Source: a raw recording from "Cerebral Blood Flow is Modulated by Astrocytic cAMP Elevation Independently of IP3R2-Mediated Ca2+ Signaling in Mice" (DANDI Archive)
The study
Astrocytes wrap the brain's blood vessels. The authors ask whether raising astrocyte cAMP changes vessel diameter, and whether that needs calcium release through the IP3 receptor type 2 (IP3R2). In the test mice, astrocytes carry bPAC, a bacterial enzyme that makes cAMP under blue light.

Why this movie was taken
It is one of many recordings, from the control group compared with the bPAC mice; it was not chosen for what it shows and may be uneventful. Male, 12 weeks, ketamine-xylazine anaesthesia; the file's strain field names an Itpr2 (IP3R2) mutant line, but the caption says only control. Somatosensory cortex from above, one-photon macroscope. Albumin-mScarlet labels plasma, so surface vessels are bright. Left: fluorescence. Right: smoothed change from the first 18 s, black -5% to white +5%. Bright lines along both walls mean widening, dark lines narrowing, one of each movement. Clip 0 to 119.2 s, 150 frames about 0.8 s apart, each averaging 4 raw frames; an excerpt of a longer recording. Blue light 18.9 to 19.9 s; dimming of all vessels then is light leak. Sideways shifts were corrected and broad brightness changes divided out. Scale not recorded; the picture may be rotated or mirrored.

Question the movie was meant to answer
Does vessel width or brightness change after a blue-light pulse in a control mouse, and if so, where and when?

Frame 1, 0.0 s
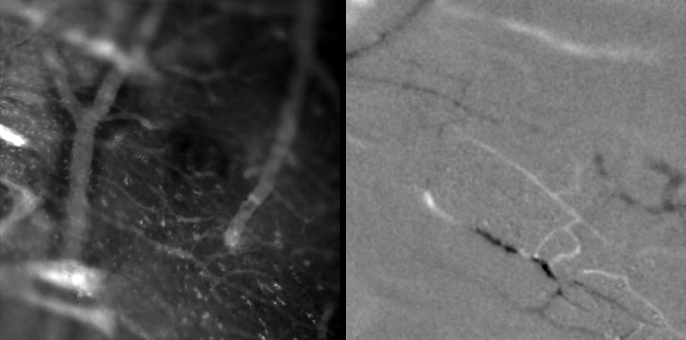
Blood is moving through the surface and shallow vessels of somatosensory cortex, where smooth muscle and pericytes set vessel calibre and astrocyte endfeet wrap the vessel wall. Albumin-mScarlet stays in the plasma and red cells exclude it, so brightness reports plasma volume: it rises when a vessel widens, but also when fewer red cells fill it. Two broad trunks with side branches stand out above a mesh of fine vessels; without flow direction I cannot say which trunks are arterial.

The experiment will deliver blue light at 18.9 s. In bPAC mice this should raise astrocyte cAMP; this control shows what light alone, or spontaneous vessel activity, does.

Even before the pulse, the bed is not static. Several fine branches sit above their 18 s average along their whole length, while a neighbouring segment and the twigs it joins sit well below it. These are mostly single lines rather than paired wall lines, and they stop or switch sign at branch points, so I suspect plasma and red cells are being shared out unevenly between branches, though small calibre changes in such thin vessels would look alike. The two trunks show no clear paired wall lines, so their width is near its baseline average.

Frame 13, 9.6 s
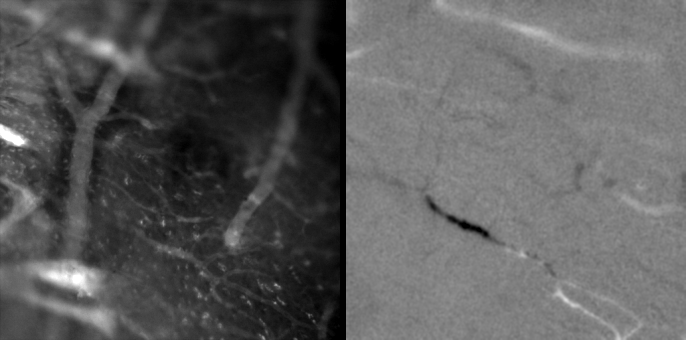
Plasma-rich and red-cell-rich stretches of blood are probably passing through the fine vessels, with no light yet delivered, and they appear to leave a small junction outward into its twigs. A long vessel and its curled side branch carry extra plasma at 0.8 s, when the junction beneath the curl is already strongly plasma-rich. At 1.6 s the long vessel fades as a twig beyond the junction fills, and by 2.4 s the plasma lies at that twig's far fork. A second stretch fills the junction at 4.0 s and the fork at 4.8 s.

The segment joining the junction to the branching trunk behaves differently. Plasma near the junction at 3.2 to 4.0 s lies mid-segment at 5.6 s and at the trunk end by 6.4 to 7.2 s, and low signal returns there by 8.8 to 9.6 s. The curl may therefore feed both the twigs and the segment, although sampling this coarse could mislead.

Such quick reversals, with a moving boundary and no paired wall lines, weaken the calibre explanation from my first note. The two trunks still show no consistent width change. This is the spontaneous variability any light response must exceed.

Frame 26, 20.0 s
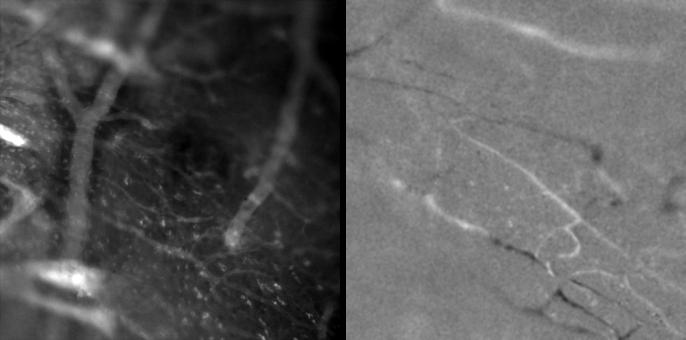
Blood still seems to leave the junction outward into the twigs, while the segment's contents drift toward the branching trunk. Plasma at the junction at 11.2 s is in the twig below it by 12.0 s, and red-cell-rich blood holding the junction from 16.0 s has entered the same twig by 17.6 s. In the segment, a plasma-rich stretch displaces the red-cell-rich one between 9.6 and 12.8 s and, after low signal briefly returns near the trunk at 15.2 s, fills the trunk end by 17.6 s. Low signal behind it spreads from the junction to mid-segment by 20.0 s. The junction thus looks like a dividing point rather than a confluence, though coarse sampling could hide faster passages.

The light pulse has just ended. At 20.0 s the long vessel and its curl carry extra plasma along their length, absent at 18.4 s. The same pathway filled at 0.8 s without light, so one frame cannot tie it to the pulse. The broad vessel at the field's edge is also raised, but it began rising before the light and did the same at 9.6 s. The two trunks show no paired wall lines, so I see no immediate calibre response.

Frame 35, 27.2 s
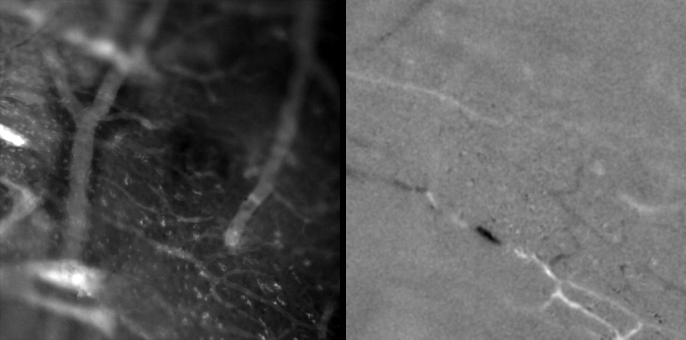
The long vessel and its curl are passing red-cell-poor blood through the junction into the twigs. At 20.8 s extra plasma strengthens in the long vessel, curl and junction. By 21.6 s it has left the long vessel and lies in the twigs and their far fork. Its brevity resembles the filling before the light, so a lasting widening is unlikely.

Plasma also enters the segment from the junction end. It lies next to the junction at 22.4 s, replaces the red-cell-rich stretch by 24.0 to 24.8 s and reaches past mid-segment by 25.6 s, moving toward the branching trunk. The junction therefore appears to share the curl's blood between twigs and segment. A new plasma stretch at the junction at 26.4 s is in two twigs by 27.2 s. In the segment, however, a short, probably red-cell-rich plug shifts from nearer the trunk at 26.4 s to mid-segment at 27.2 s, so its direction may already be changing.

Both trunks still lack paired wall lines: no calibre response is visible about 7 s after the light.

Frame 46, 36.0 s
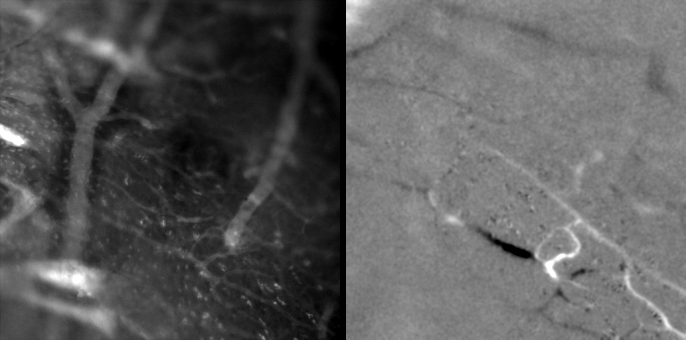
The fine network is still passing plasma-rich and red-cell-rich blood in turn, and the long vessel now repeats what it did around the light. Extra plasma fills the vessel and its curl at 30.4 s, is gone by 32.0 s, and returns from 35.2 s, strongly by 36.0 s. Recurring about 10 and 16 s after the pulse, as it occurred before it, makes the 20 s episode look more like spontaneous variation than a light response.

The curl looks like a bridge feeding the junction. Its plasma reaches the junction at 30.4 s, peaks there at 31.2 s as the nearest twig fills, and lies at the twig's far fork by 32.0 s. Red-cell-rich blood follows at the junction at 32.8 s. It also enters the segment, reaching mid-segment by 34.4 s, then hardly advances by 36.0 s while the curl refills the junction behind it. Blood thus leaves readily through the twigs but slowly through the segment.

The trunks show no paired wall lines. A faint dip where a side branch meets one trunk, at 32.0 and 36.0 s but absent at 34.4 s, is flicker rather than narrowing.

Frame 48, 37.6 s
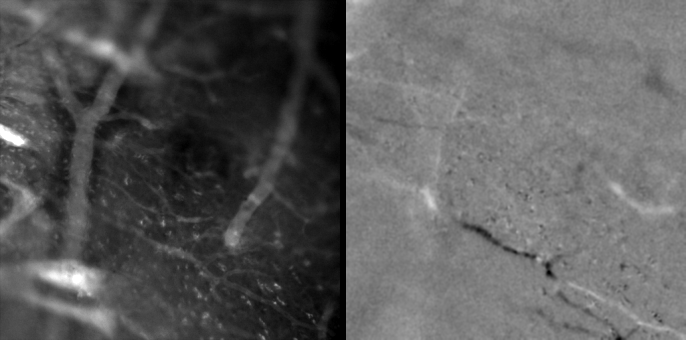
The junction is passing the curl's plasma outward into a twig, so this plasma leaves within a frame or two rather than waiting in the segment. The long vessel and curl, plasma-rich at 36.0 s, lose their extra signal by 36.8 s, when the junction and the main twig beyond it are strongly filled out to the fork. By 37.6 s the junction has turned low, probably with red-cell-rich blood, and the twig keeps only a fading remnant. That order fits a vessel dividing its flow among branches.

In the segment, the older low-signal stretch advances slightly toward the branching trunk, with plasma concentrated at the trunk end by 37.6 s. Exchange through the segment therefore looks slower than exchange through the twigs.

A faint raised line follows the trunk's near side at 37.6 s, without a matching opposite wall. It is probably an overlying fine vessel or a brightness change on one side rather than widening, and it does not tell me whether the trunk is an artery or a vein.

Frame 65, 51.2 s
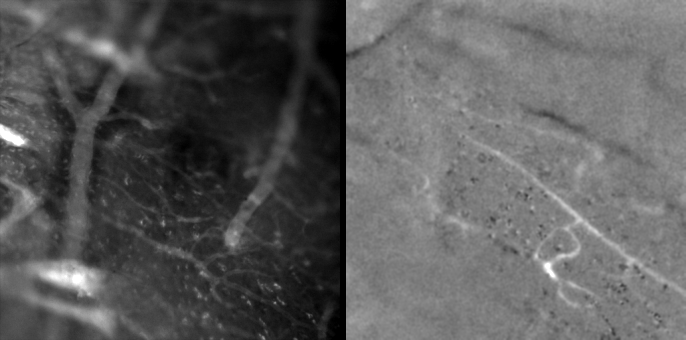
The small branching vessel now carries blood toward its junction in the segment, and one transit can be followed. Plasma appears at the trunk end at 44.0 s, lies a little farther along at 44.8 to 45.6 s and reaches mid-segment by 46.4 s, pushing a red-cell-rich stretch ahead of it to the junction end by 46.4 s. This is opposite to the earlier drift toward the trunk, so the segment probably reverses, unless faster slugs pass unsampled.

The twigs keep filling after the junction. Extra plasma lies in the long vessel and curl at 39.2 s, peaks at the junction at 40.0 s and is at the far fork by 40.8 s. It is again in the long vessel and curl at 47.2 s, with the twigs strongest at 48.0 s. At 51.2 s the long vessel refills together with its curl, whose two limbs form a loop emptying near the junction. These recurrences, up to 31 s after the light, again suggest spontaneous redistribution of red cells.

The line along the trunk's near side strengthens at 40.0 s but also outlines upper branches, and it fades by 48.8 s. No paired wall lines persist: I see no sustained calibre response.

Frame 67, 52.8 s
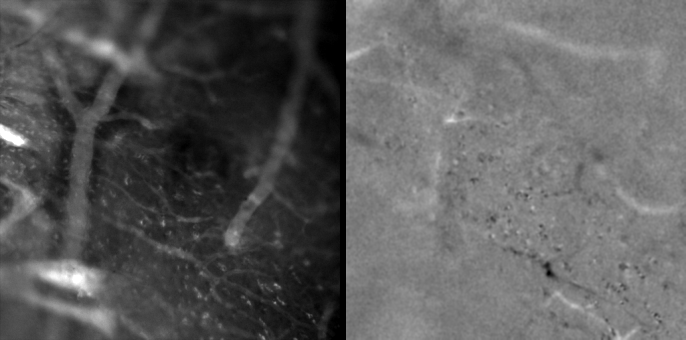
The junction again hands plasma from the curl outward into its twigs. At 51.2 s extra plasma fills the long vessel, curl and junction. By 52.0 s the long vessel and most of the curl have returned to baseline, while two twigs beyond the junction and their fork have brightened strongly. By 52.8 s low signal, probably red-cell-rich blood, occupies the junction and one twig, leaving plasma only in part of the other. The same order has followed earlier fillings of the curl, so the twigs are probably branches fed through the junction.

The segment's own share in this is unclear. Its low-signal stretch lies nearer the junction at 52.0 to 52.8 s than before, which would fit red-cell-rich blood following the plasma into the twigs, but the curl could supply those cells too.

The edge vessel and a broad upper vessel have switched from below to above baseline as single bands, suggesting brief content changes. A faint line returns on one side of the branching trunk without an opposite partner, so no widening is evident 33 s after the light.

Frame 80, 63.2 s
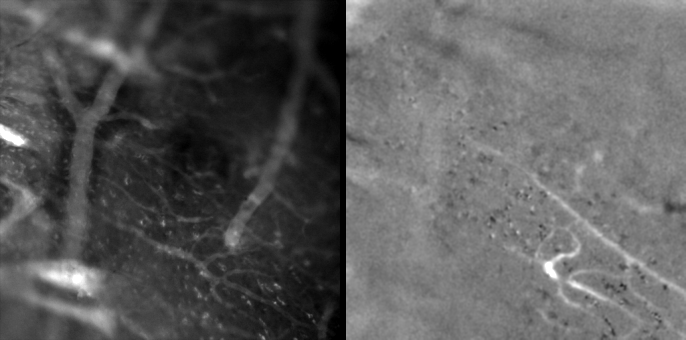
The junction is again passing alternating plasma-rich and red-cell-rich blood outward into the twigs. Low signal fills the junction and adjoining segment at 54.4 s, and by 55.2 s the junction has cleared while a twig below it has turned low. Plasma at the junction and in two twigs at 56.0 s has moved to their outer parts by 56.8 s. A weak filling of the curl at 59.2 s is followed by plasma in the main twig at 60.0 s.

The segment is harder to read. Its trunk end is plasma-rich for most of this interval, from 54.4 s and again from 56.8 s. Some plasma near the junction at 60.0 to 60.8 s lies toward mid-segment by 61.6 s, as if drifting toward the trunk, but the plasma already there could have spread the other way.

Extra plasma continues across the trunk at 54.4 and 57.6 s, and along its near side at 56.0 and 60.0 s. These look like thin overlying vessels, so they do not show whether the trunk is a vein.

At 63.2 s the long vessel, curl, junction and twigs carry extra plasma together, a filling that was absent at 61.6 s. No trunk shows paired wall lines 43 s after the light ended.

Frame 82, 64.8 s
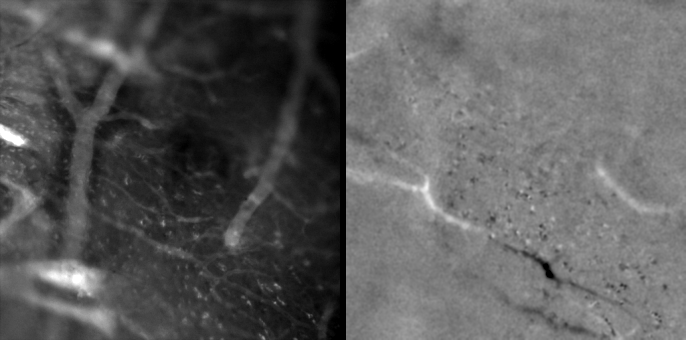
The plasma that filled the junction has gone outward into the twigs, and red-cell-rich blood has replaced it. By 64.0 s the long vessel and curl have lost their extra plasma, which now lies in two twigs and their fork. By 64.8 s low signal fills the junction, the adjoining segment and the start of a feeding path into one twig, leaving plasma only farther out. That is the order expected when a parent vessel divides.

Strong plasma signal has meanwhile replaced a faint low stretch at the segment's trunk end. It was not seen mid-segment on the way, and the vessel continuing across the branching trunk brightens with it, so this plasma more likely entered from the trunk side than from the junction. The junction may therefore receive blood from two sources, the curl and the segment, whose red-cell content varies independently.

The outlying plasma crosses the branching trunk and continues beyond it, strengthening the case for a thin overlying vessel. Another fine vessel similarly fills across the second trunk from 64.0 s. Neither trunk shows paired wall lines 45 s after the light.

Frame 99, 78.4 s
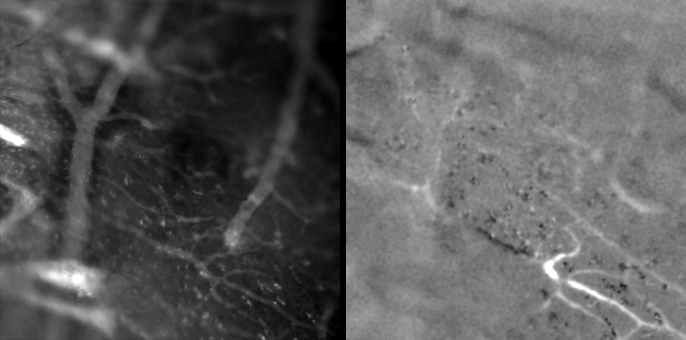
The small branching vessel now appears to send blood toward its twigs through the segment as well as through the curl. At 67.2 s plasma fills the stretch from the trunk end to mid-segment. By 69.6 s it reaches a short, low-signal, probably red-cell-rich plug near the junction, and it enters the junction by 72.0 s and two twigs by 72.8 to 73.6 s. Several twigs filling just after the junction fits one slug dividing from a parent vessel, so a small diverging arteriole is the better guess for this branch point.

The segment's supply is not steady. A compact plasma stretch beside the junction at 74.4 s drifts slightly back toward mid-segment by 76.8 s, as if flow there had nearly stalled.

The strongest filling comes by the other route. The long vessel and curl turn plasma-rich at 77.6 s, and at 78.4 s the junction and several twigs fill strongly while the segment behind them is low. The curl therefore probably supplied this slug.

The one-sided line on the branching trunk varies but has no opposite partner. No calibre response is visible in either trunk about 58 s after the light ended.

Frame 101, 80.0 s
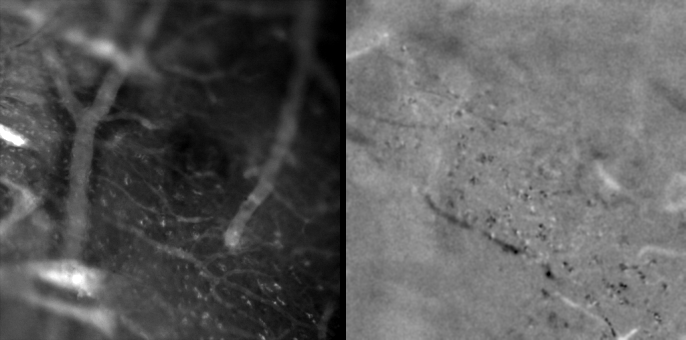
The small branching vessel is probably sending red-cell-rich blood into its twigs behind the plasma slug, which strengthens the diverging-arteriole reading. At 79.2 s the curl has lost its extra plasma and the junction nearly has, while two twigs remain filled and plasma reaches a more distant fork. The low-signal stretch now runs from beside the branching trunk almost to the junction. By 80.0 s low signal has reached the junction itself, and the stronger twig has cleared near its origin but still holds plasma at the fork. The plasma thus leaves from the junction outward, as expected if the parent vessel feeds the twigs. The neighbouring twig clears more slowly, suggesting unequal flow between branches.

The thin vessel crossing the branching trunk swings from raised to slightly low within 0.8 s, again fitting changing contents. Neither trunk shows paired wall lines 60 s after the light ended, so no calibre response is apparent.

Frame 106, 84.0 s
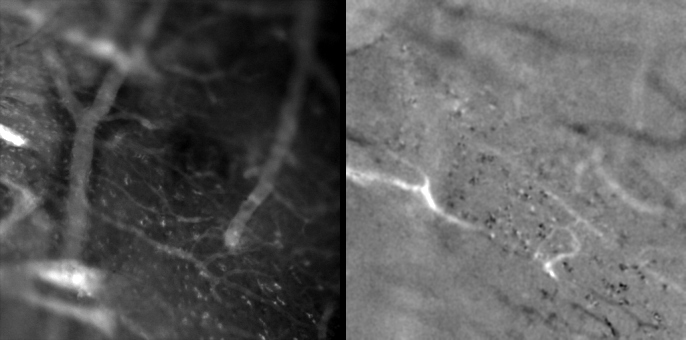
The segment carries plasma first toward and then apparently away from the junction, so its own direction stays unresolved even though the twigs behave as branches. Plasma lies mid-segment at 80.8 s and reaches almost to the junction by 81.6 s, with low-signal, probably red-cell-rich blood ahead of it in the junction and twigs. By 82.4 s, however, low signal extends from the junction toward mid-segment, and the plasma's edge recedes toward the branching trunk through 84.0 s. At 84.0 s the junction, curl and long vessel carry extra plasma while the adjoining segment is near baseline, as if the curl supplied it. When the curl delivers more blood it may hold back or briefly reverse the segment, though quick slugs passing unsampled would look similar.

The thin vessel across the trunk stays plasma-rich from 81.6 to 84.0 s, as one band, so changed contents are likelier than widening, though slight dilation would look similar. Neither trunk shows paired wall lines 64 s after the light.

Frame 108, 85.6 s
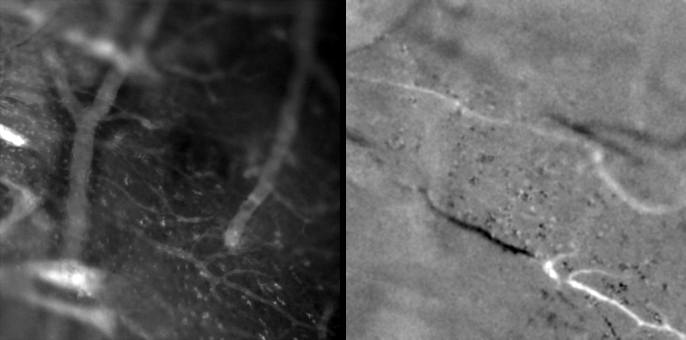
The junction is passing plasma from the curl into its twigs while red-cell-rich blood takes over the segment. The long vessel, curl and junction fill strongly at 84.8 s. By 85.6 s the long vessel is back near baseline and the curl has largely cleared, but the junction is still plasma-rich and the main twig has become strongest, with plasma now at its far fork. The slug is therefore moving outward from the junction.

The segment changes separately. Plasma next to the branching trunk drains first: by 84.8 s it remains only in the thin vessel beyond the trunk, and by 85.6 s it has gone from there too. The segment has meanwhile turned strongly low almost to the junction. These cells could have entered from the trunk end behind the departing plasma or been pushed in from the junction; one frame cannot say. The swing from baseline to strongly low within 0.8 s, as one band, fits red cells better than constriction.

Another fine vessel gains plasma signal along its length toward the second trunk. Neither trunk shows paired wall lines, 66 s after the light.

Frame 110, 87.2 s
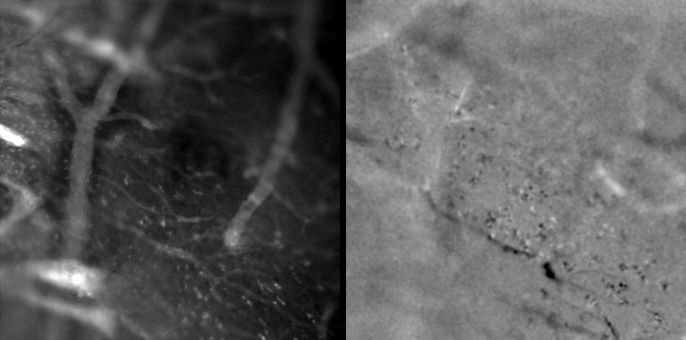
The small branching vessel is probably pushing red-cell-rich blood into its twigs behind the plasma. By 86.4 s the junction has lost its extra plasma, while the segment stays low and the main twig still holds plasma farther out. By 87.2 s low signal is concentrated in the junction and begins to tint the twigs, and the segment recovers from its trunk end. That order, with low signal leaving the segment as it enters the junction, favours a small diverging arteriole fed at this moment through the segment, although a separate stretch passing unsampled could look the same.

The fine vessel leading toward the second trunk also clears within 1.6 s, leaving a short single band across that trunk, as a passing plasma-rich stretch would.

A faint line strengthens along the branching trunk's near side and reaches the segment's end, perhaps plasma arriving there. It has no clear opposite partner, so no widening is evident 67 s after the light.

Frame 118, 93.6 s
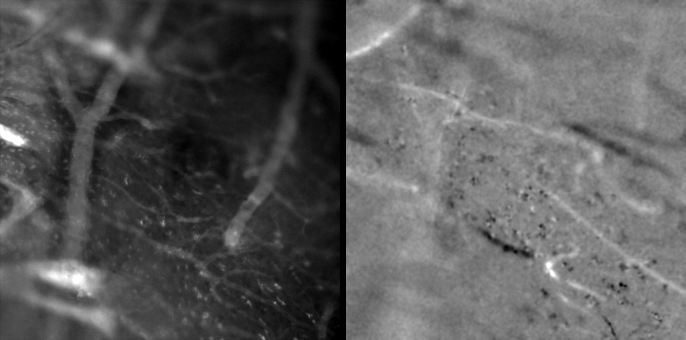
The twigs keep draining the junction, but the segment changes in a way that fits neither flow direction alone. At 88.0 s low plasma signal runs through the junction into at least two twigs, and it has mostly cleared by 89.6 s, as a diverging arteriole would show. Plasma then spreads from beyond the branching trunk to mid-segment by 90.4 s. At the same moment the junction turns low, and by 91.2 s that low signal stretches back to mid-segment while the plasma withdraws toward the trunk. Brief reversal of the segment, or slugs passing unsampled, could explain this.

At 93.6 s the junction becomes strongly plasma-rich while mid-segment stays low, and the twigs are only starting to fill. The long vessel, raised only in its outer part at 92.8 s, and the curl carry extra plasma along with it. The curl is therefore the likelier source, with no need for flow back from the twigs.

The fine vessel linking the trunks fills at 89.6 s, empties, and refills by 93.6 s. The upper edge vessel stays raised from 90.4 s as one band. Neither trunk shows paired wall lines 74 s after the light ended.

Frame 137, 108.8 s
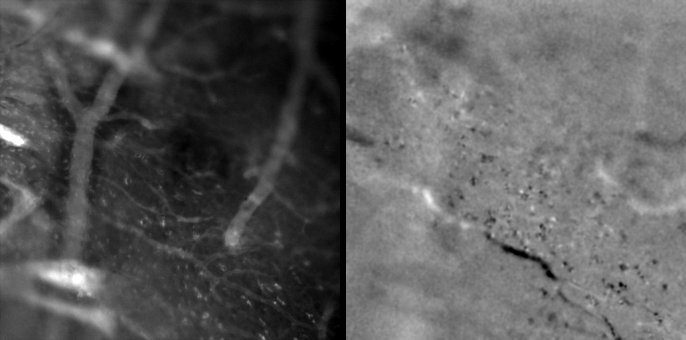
The small branching vessel keeps exchanging plasma-rich and red-cell-rich blood, and its segment changes direction again. From 93.6 to 98.4 s, low plasma signal moves from mid-segment to the junction, and plasma fills the trunk end behind it, as an arteriole feeding its twigs would show. By 100.8 s, however, low signal lies only mid-segment while the junction regains plasma, and by 104.0 s most contrast has faded.

Low signal then builds at the junction from 106.4 s and spans junction to mid-segment by 108.0 to 108.8 s, with plasma still at the trunk end. One twig turns low only after the junction does, so these red cells probably arrived through the curl, or passed the trunk end unsampled, rather than coming back from the twigs. Because low signal keeps returning to this stretch, slight local narrowing cannot be excluded.

The long vessel has cleared by 96.0 s; the linking vessel clears then too but fills again at 101.6 s. A curved vessel crossing the second trunk stays raised as a single band. Neither trunk shows paired wall lines 89 s after the light.

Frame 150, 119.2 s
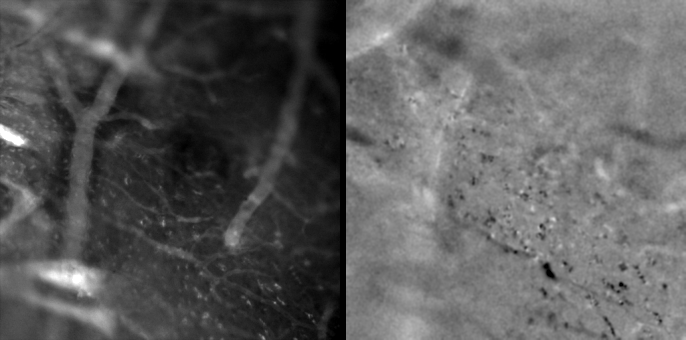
The small branching vessel is probably delivering red-cell-rich stretches toward its twigs. Low plasma signal runs from the trunk end to mid-segment at 116.0 s, is compact mid-segment with plasma behind it at 117.6 s, and is concentrated at the junction by 119.2 s. A shift from mid-segment to junction also occurs between 110.4 and 112.0 s. Because the low stretch travels while the vessel behind it recovers, fixed local narrowing, which I left open at 108.8 s, is less likely. These runs fit a small diverging arteriole.

Its other feed is active too. The long vessel and curl fill at 109.6 s, more strongly than at any earlier time, the junction follows at 110.4 s and the main twig holds the last of the plasma at 111.2 to 112.0 s. Such a passing plasma-rich episode, strongest 90 s after the light, argues against a tie to the pulse.

The branching trunk's one-sided line is strongest near 113.6 s and still present at 119.2 s, over a slow brightening of the whole trunk of about 1%, which bleaching of the background could produce. With no paired wall lines and stable width in either trunk, this control shows no sustained calibre response 99 s after the pulse, only spontaneous red-cell redistribution.

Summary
Smooth muscle and pericytes set vessel calibre in this cortex, and branching divides plasma and red cells unevenly among fine vessels, which models and in vivo work link to fluctuating microvascular flow (PMC6750893). Albumin-mScarlet marks plasma, so a thin vessel brightens when it widens or holds fewer red cells. Contents already shifted repeatedly from 0 to 18.4 s, before any light, and went on doing so to 119.2 s. Travelling boundaries make changing red-cell content likelier than wall movement.

A long vessel and its curled branch gained plasma signal together at 0.8 s, then near 20.8, 30.4, 36.0, 39.2, 47.2, 51.2, 63.2, 77.6, 84.8, 93.6 and 109.6 s, usually clearing within two seconds. The signal reaches the junction with the curl or about 0.8 s after the long vessel, and passes outward along the twigs 0.8–1.6 s after the junction. That order held before and after the light, so the junction probably divides blood, as on the arteriolar side. The segment joining it to the branching trunk changed direction: toward the trunk at 3–7 and 22–26 s, toward the junction at 44–46, 67–73 and 116–119 s.

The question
The large vessels show no calibre response to the light in this control mouse. The widths of both trunks, averaged over 20 s, stayed within about 1% of baseline throughout, whereas vessels in a bPAC recording of the same study widened by 3–5% for tens of seconds. A faint line on one trunk is one-sided, and the trunk's slow brightening of about 1% comes without widening. Fine-vessel brightness does change after the pulse, including at 20.0 s, but the same pathway filled at 0.8 s, so nothing ties it to light. One filling in 19 s before the pulse and about eleven in 99 s after it is too short a baseline to exclude a change in rate. The movie answers partly: clearly against a trunk response of several percent, weakly for small or fine-vessel changes. It has one pulse, walls in thin vessels are unresolved, and the brightness correction could hide a field-wide change.

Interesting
1. The long vessel and curl repeatedly fill with plasma-rich blood, about 4–20 s apart, usually as a large edge vessel dips. A shared upstream cause, such as vasomotion or breathing, or uneven red-cell splitting could drive this; breathing would be undersampled. I am fairly sure of the recurrence, unsure of the cause. Record respiration, upstream diameter and labelled red-cell flux, fast and without light.

2. The segment seems to reverse while the twigs do not. It may link two feeds, the curl and a vessel crossing the trunk, whose pressures nearly balance. In rats, anastomoses between cerebral artery territories carry little or no visible flow until one artery is blocked (PMC7067739). I am fairly sure of the outward twig order, but only moderately of reversal, since slugs may pass between samples. Fast line scans with labelled red cells, tracing both feeds to a pial artery or vein, would decide.

3. Bright puncta lie between the vessels, and many slowly change brightness, more of them fading than brightening, steadily from about 20 s to 119.2 s. Their positions do not shift on average, so tissue drift is unlikely; bleaching of tracer-filled cells or autofluorescent deposits is likelier, though a small focus change is possible. I am sure of the slow change, not their identity. Image before tracer injection, then stain for perivascular macrophages and vessel walls.

